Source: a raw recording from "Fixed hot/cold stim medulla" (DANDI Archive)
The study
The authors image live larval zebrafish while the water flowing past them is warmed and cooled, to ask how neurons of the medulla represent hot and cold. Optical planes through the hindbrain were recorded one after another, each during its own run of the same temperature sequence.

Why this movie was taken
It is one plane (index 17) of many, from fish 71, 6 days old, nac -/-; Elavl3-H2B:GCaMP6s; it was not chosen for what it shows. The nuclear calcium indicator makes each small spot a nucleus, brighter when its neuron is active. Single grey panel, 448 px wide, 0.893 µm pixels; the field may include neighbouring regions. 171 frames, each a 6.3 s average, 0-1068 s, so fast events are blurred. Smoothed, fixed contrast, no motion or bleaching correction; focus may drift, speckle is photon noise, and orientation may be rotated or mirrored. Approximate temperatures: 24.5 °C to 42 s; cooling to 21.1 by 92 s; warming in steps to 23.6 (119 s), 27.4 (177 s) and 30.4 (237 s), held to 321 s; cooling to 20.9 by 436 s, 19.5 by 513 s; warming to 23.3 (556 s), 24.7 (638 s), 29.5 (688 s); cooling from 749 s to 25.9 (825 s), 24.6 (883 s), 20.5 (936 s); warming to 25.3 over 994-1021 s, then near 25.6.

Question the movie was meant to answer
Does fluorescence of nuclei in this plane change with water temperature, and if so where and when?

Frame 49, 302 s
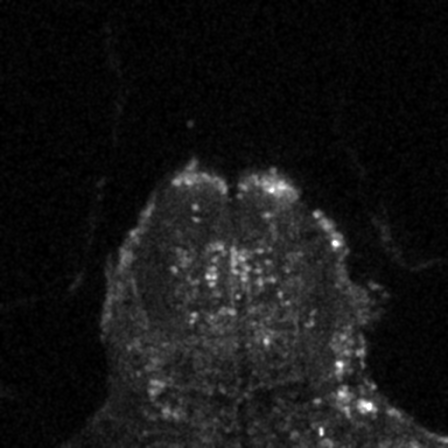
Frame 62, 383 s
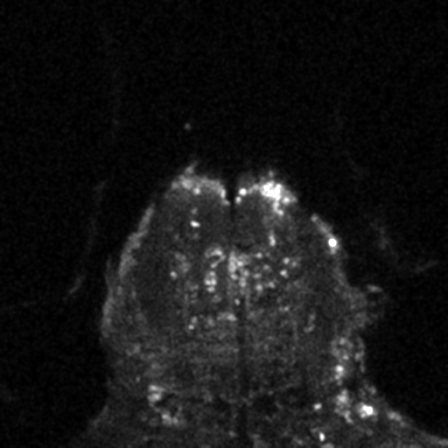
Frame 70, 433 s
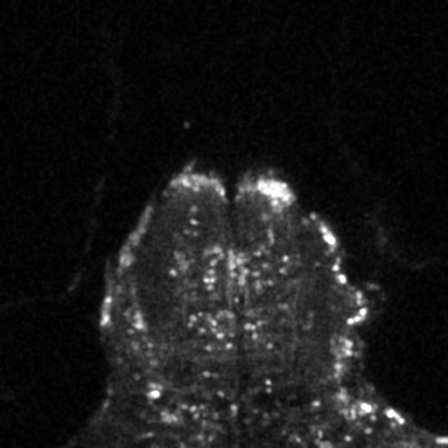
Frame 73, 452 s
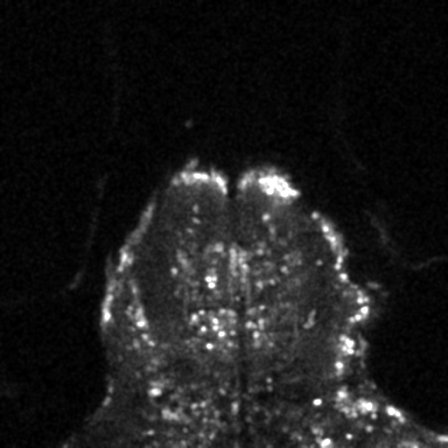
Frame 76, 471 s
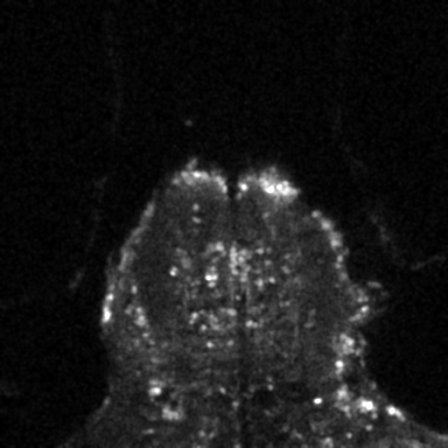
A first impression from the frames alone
Heat candidate with hysteresis: off near 26 °C on cooling, yet not on at 26-29 °C on warming. Frames: the nucleus is clear at 302-364 and 760-792 s and gone by 383 and 823 s with the column layout unchanged, so both switch-offs (about 26-26.6 °C) are well supported. In warming it is dark while the water passes through the same temperatures, and it appears only late in each hot period (notes: 258 and 735 s). A few seconds of nuclear calcium lag should not produce so large an asymmetry; heat integration or a latch-like persistent state could. Caution: in these sheets it is obvious only once the columns section is back (302, 760 s) and not at 270 or 729 s, so the late onset may partly reflect depth. The off point is the stronger evidence.

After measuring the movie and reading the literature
Heat cell; late onset confounded by focus shift
One hindbrain nucleus in a young zebrafish glows when the water is hot and goes dark near 26-27 °C on cooling, but warming also moves the brain out of the imaged plane, so this movie cannot tell whether its late switch-on is a slow heat response or a focus effect.

The decisive test cannot be run on this movie. Hysteresis needs the cell seen in one plane on the way up and on the way down; 0 of 18 warming frames above 25.6 °C lie in or near the section seen on cooling.

What is seen is one heat-activated nucleus beside the midline, rostral to the columns. It is lit late in 2 of 2 hot periods and goes dark on 2 of 2 cooling ramps, between 26.3 and 25.8 °C and between 27.0 and 26.7 °C. In the second ramp the section does not change as it goes dark. In the first it shifts somewhat, though hot frames further from the columns plane still show the cell. It is dark in the columns plane at 24-25.6 °C. The off point is therefore well supported.

The late switch-on is also seen, but its cause is untested. Warming changes the section within one or two frames, and the section creeps back late in each plateau. In the first plateau brightness follows depth even after allowing for time (partial 0.76), and a memoryless temperature curve with a depth gate explains 83% of the variance, with a gate width chosen afterwards. That favours focus.

Other measurements go the other way. In the second plateau brightness follows time rather than depth (partial 0.83 against 0.37). In pairs of hot frames matched for depth the later is brighter in 14 of 16, although frames are reused. Trained on one cycle and tested on the other, a 60 s lag scores 0.61 and 0.63, the depth gate 0.55 and 0.33. Restricting to frames with index above 0.10, a 50 s lag raises the fit from 0.65 to 0.86. The low-index comparison, 119 against 123, hardly separates heat from cold (86) and decides nothing. Small drift below the resolution of the index could explain these, since drift and time run together, but that is inference.

I put depth alone at 48%, a slow response at 35% and a latch at 7%. A latch is not required, as a 40 s filter brings both transitions to about 28-29 °C.

The nucleus was re-identified in none of five other movies. Loops in their heat nuclei are visible in four, but four lack matched warming frames. In the steadiest, fish 76, the group shows almost no loop in the second cycle, yet 4 of 12 nuclei do. Cold nuclei fit best without lag in 6 of 6 movies, but are seen in one section and are not a clean control.

No source paper was found. The nearest paper opened reports sustained, later warm responses in mouse cortex, on a much shorter scale. I label the claim as most likely artefact because depth leads narrowly; the verdict on interpretation is that this movie cannot tell.

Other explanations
1) Slow heat response of the cell or its inputs, time constant about 40-60 s, no latch: about 35%. For: the same 60 s is chosen from either cycle and predicts the other (0.61, 0.63); a 40 s filter puts on and off near 28-29 °C. Against: with index above 0.30, lag adds little (0.86 to 0.88); plateau 1 partial for time is -0.50; adding depth to lag did not transfer (0.61, -0.99, overfitting).
2) Latch or true two-threshold hysteresis: about 7%. For: dark or faint at 29.5-29.8 °C on warming, lit at 27 °C on cooling. Against: graded rise; a lag alone closes the loop; no matched comparison.
3) Delayed heating of the tissue or thermometer offset: about 5%. Against: cold nuclei have median best lag 0 in 6 of 6 movies, although cold is viewed in one section and so is not a clean control.
4) Whole signal is depth, or noise: about 5%. Against: off in cycle 2 with the section unchanged; same position in both cycles.

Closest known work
Nearest opened: PMC9946826 (passages). Mouse cortex, two-photon imaging; warm responses later and sustained and tied to absolute temperature, cool responses faster and tied to change. Same: sustained warm response and a warm-cool timing difference. Differs: mouse, skin stimulus, latencies far below tens of seconds; no temperature loop in the passages read.
PMC10624821 (passages): fly second-order thermosensory neurons, rate-driven or absolute-temperature types. Same: rate versus absolute temperature. Differs: fly, electrophysiology, fast stimuli.
PMC7318612 (not opened; abstract): z-motion artefacts and their correction in single-plane imaging. Same: the confound. Differs: mouse synapses, movement-driven.
What would be left as new is a tens-of-seconds warm response or separate on and off temperatures in a zebrafish medullary cell; neither is established here.

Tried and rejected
A first version of this report gave depth 75%; the extra tests in a check went partly against it and lowered that. Candidate (267,216) rejected because it is bright at 24 °C. Fixed-mask trace replaced by tracked peak (cell shifts about 4 px); coarse depth index saturated and was replaced. Random-position null (99th percentile 510) includes other active nuclei, so is not a noise floor. 'Early-warming heat nuclei' (0-49 per movie) not used, depth match poor. In f76 the two best-matched frames (31, 32; activity 0.83, 0.82) lie in and just after a dip from 29.9 °C, so they do not test onset. In f76 4 nuclei with a good fit prefer a lag of 90 s although the plane is steadier, which speaks against depth as a general cause.
Processing: each frame is a single optical plane, not a projection. A 6.3 s average cannot make a 50-90 s delay, but can mix two depths within a frame; the lack of axial correction can produce the late onset. Gamma was inverted and the peak (805 of 1000) is not saturated; excerpting is excluded because the whole run is shown.

